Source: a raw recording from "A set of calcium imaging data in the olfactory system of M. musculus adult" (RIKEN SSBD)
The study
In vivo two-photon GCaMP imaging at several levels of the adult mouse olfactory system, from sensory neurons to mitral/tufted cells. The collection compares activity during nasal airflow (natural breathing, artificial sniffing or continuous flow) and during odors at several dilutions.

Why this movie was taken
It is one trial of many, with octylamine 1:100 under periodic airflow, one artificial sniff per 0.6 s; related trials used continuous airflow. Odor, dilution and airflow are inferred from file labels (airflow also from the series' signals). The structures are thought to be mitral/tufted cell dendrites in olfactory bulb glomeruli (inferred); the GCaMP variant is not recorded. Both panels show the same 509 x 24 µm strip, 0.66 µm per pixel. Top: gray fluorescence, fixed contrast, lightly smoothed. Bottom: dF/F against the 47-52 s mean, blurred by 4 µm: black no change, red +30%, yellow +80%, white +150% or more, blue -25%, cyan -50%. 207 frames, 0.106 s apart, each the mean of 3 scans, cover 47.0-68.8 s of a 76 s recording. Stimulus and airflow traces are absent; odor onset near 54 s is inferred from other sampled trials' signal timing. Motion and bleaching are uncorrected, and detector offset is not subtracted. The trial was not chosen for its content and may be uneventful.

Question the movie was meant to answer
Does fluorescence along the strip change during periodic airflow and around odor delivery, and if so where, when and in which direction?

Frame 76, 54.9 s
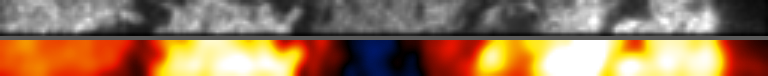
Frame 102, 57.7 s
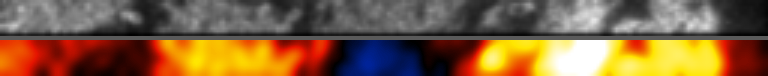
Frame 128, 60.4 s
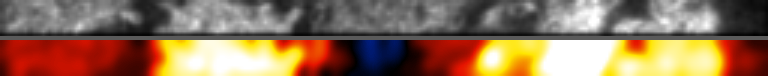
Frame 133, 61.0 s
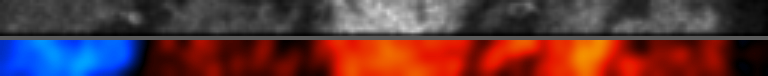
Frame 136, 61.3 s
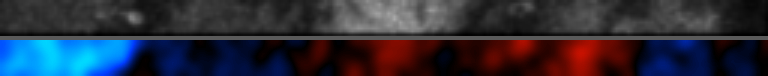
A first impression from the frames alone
The strongly airflow-driven tuft loses the top of its cycle during odor, then rebounds for one sniff. Seen: core peaks fall from about +25% to under 10% during odor, while troughs deepen only slightly, to near -30%. At 61.0-61.1 s the core jumps to +55-60%, over twice a pre-odor peak, as its neighbours drain, then returns to about +25% at 61.7 s. The burst falls where the pre-odor rhythm predicts a peak (54.5 s plus eleven 0.6 s cycles), so the sniff clock was kept. Removing the peak without lowering the floor fits gating of a phasic input, such as presynaptic or feedforward inhibition, better than tonic hyperpolarization. Rebound firing, recovered transmitter release or a brief pressure change when the odor valve closes could each give the single large burst. Background notes say a repeat trial shows both effects.

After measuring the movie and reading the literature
Odor mutes airflow rhythm, then one big overshoot
In one spot of the mouse smell centre that normally brightens with every puff of air, an odor cut most of that brightening, and the first air puff after the odor gave a single response more than twice the usual size, in both trials examined with pulsed air.

Tufts of mitral/tufted cells (identity inferred) in this strip follow artificial sniffs 0.6 s apart. I measured fluorescence from the gray panel of the main trial and all three related trials.

The observation holds in 2 of 2 periodic-air trials, in one glomerulus of the five bright regions measured. Core peaks average +36% before octylamine, +7% during it, and +84% on the first sniff after; the repeat gives +30, 0 and +82%. Cycle means agree: about 0, -15 to -20, then +39 to +40%. The burst has the spatial profile of an ordinary sniff response (r about 0.95) and is confined to that glomerulus. Motion, saturation, spill, repeated frames and three-scan averaging do not produce it. Limits: the right third is little suppressed, and peaks remain below pre-odor size to 69 s.

Cause is untested: there is no blank valve switch, pressure trace, dilution series or presynaptic signal. The reader's argument that loss of peaks without deeper troughs favours gating is not decisive, because troughs fall 5-6 points and indicator decay may limit them. Clock timing is weak evidence against a valve effect, since odor delivery appears sniff-locked.

The continuous-air trials narrow the options. There the odor excites the same core (+92 and +96%, then about +30-35%) in 2 of 2 trials, so pure odor inhibition fits poorly. Its small ripple runs about half a cycle from neighbour G2, though with a sizeable second harmonic, and its onset is no earlier than G1's. No oversized event follows the last pulse. I favour direct odor drive countered at high odor level, by bulbar inhibition or sensory-neuron saturation, and released as odor falls (about 55% together). A flow change at the valve, receptor antagonism and intrinsic rebound remain. Persistently low peaks after the burst do not fit simple release.

The record has no text or figures. The likely paper, Iwata 2017, was unreadable here and may already plot these traces. The nearest paper opened, PMC8059884, shows odor suppression of M/T glomeruli mirrored in glutamate. PMC11908152 gives rise-then-fall concentration responses, PMC6397952 responses on the sniff after a concentration step, and PMC3578271 OFF responses in interneurons. In ten searches I did not find the one-sniff overshoot of an airflow-driven tuft or its dependence on airflow mode. It is a reproducible new case of a known kind, counted in one glomerulus and two offsets.

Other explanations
1. Valve-linked change of flow or pressure (18%). Untested and not excluded: the core is strongly airflow-driven and odor delivery appears locked to the sniffs, so clock-locking does not count against it. Against: G1, equally airflow-driven, has no burst in 2 of 2 trials (but is falling to -65% and may be unable to respond); no oversized event at offset in 2 of 2 continuous trials; suppression is uneven inside one glomerulus.
2. Pure odor inhibition or antagonism of the sensory neurons, with release (15%). For: PMC8059884 reports suppressed M/T calcium nearly always with suppressed glutamate. Against: the same core is excited by odor in 2 of 2 continuous trials.
3. Intrinsic post-inhibitory rebound (10%). Against: the burst waits for the sniff clock; no oversized burst under continuous air.
4. Motion, saturation, spill, sampling or averaging (2%): tested and rejected.
'Gating rather than tonic hyperpolarization' is not decided: troughs fall 5-6 points (to -39 to -46% at 10% spill subtraction), indicator decay may limit them, and under continuous air the core reaches a lower level (0.165 against 0.22, if contrast is equal).

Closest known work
Nearest opened: PMC8059884, inhalation-linked glutamate and calcium in M/T glomeruli, suppression mirrored in glutamate. Same: odor suppression of M/T glomerular signals. Left as new: the one-sniff overshoot after odor in an airflow-driven tuft, and its absence under continuous air.
PMC11908152 (opened): nearly half of M/T glomeruli rise then fall with concentration, explained by inhibition. Same: mechanism favoured here. Differs: awake mice, concentration series; no match for the rebound and post-odor terms searched.
PMC6397952 (opened): M/T cells responding on the sniff after a concentration step; 46 of 49 follow the sign of the change. Differs: here removal of odor raises activity, the minority direction.
PMC3578271 (opened): OFF calcium responses in juxtaglomerular cells. Differs: interneurons, not tufts.
PMC13116878 (opened): airflow drives glomeruli unevenly; cites Iwata 2017.
PMC7198493 (opened): depolarization silencing of sensory neurons, chiefly when lacking OMP; only indirect support for saturation.
PMC7335155: abstract opening only. PMC4633092: not in the open collection.

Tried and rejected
Sampling or averaging: each frame averages 3 scans and there are about 5.7 frames per sniff, so peak height varies with phase; simulated, this gives only +31.5 to +37.6% (main) and +26.1 to +31.3% (repeat), not +84/+82% or +7/0%. Averaging can blunt true peaks and limits fine timing. Excerpting to 47-68.8 s hides whether peaks later recover. The narrow strip hides other glomeruli. The blur in the lower panel was avoided by using the gray panel, which is lightly smoothed and 8-bit; detector offset is not removed, so percentages are lower bounds if it is positive. Also rejected: motion, core saturation, repeated frames, neighbour spill (it may supply part of the residual rhythm). Withdrawn from the first draft: the core leading G2 by 0.1-0.2 s as evidence; the half-maximum lead is 0.05-0.07 s and G1 ties. A check failed on a script error and was rerun as a check.

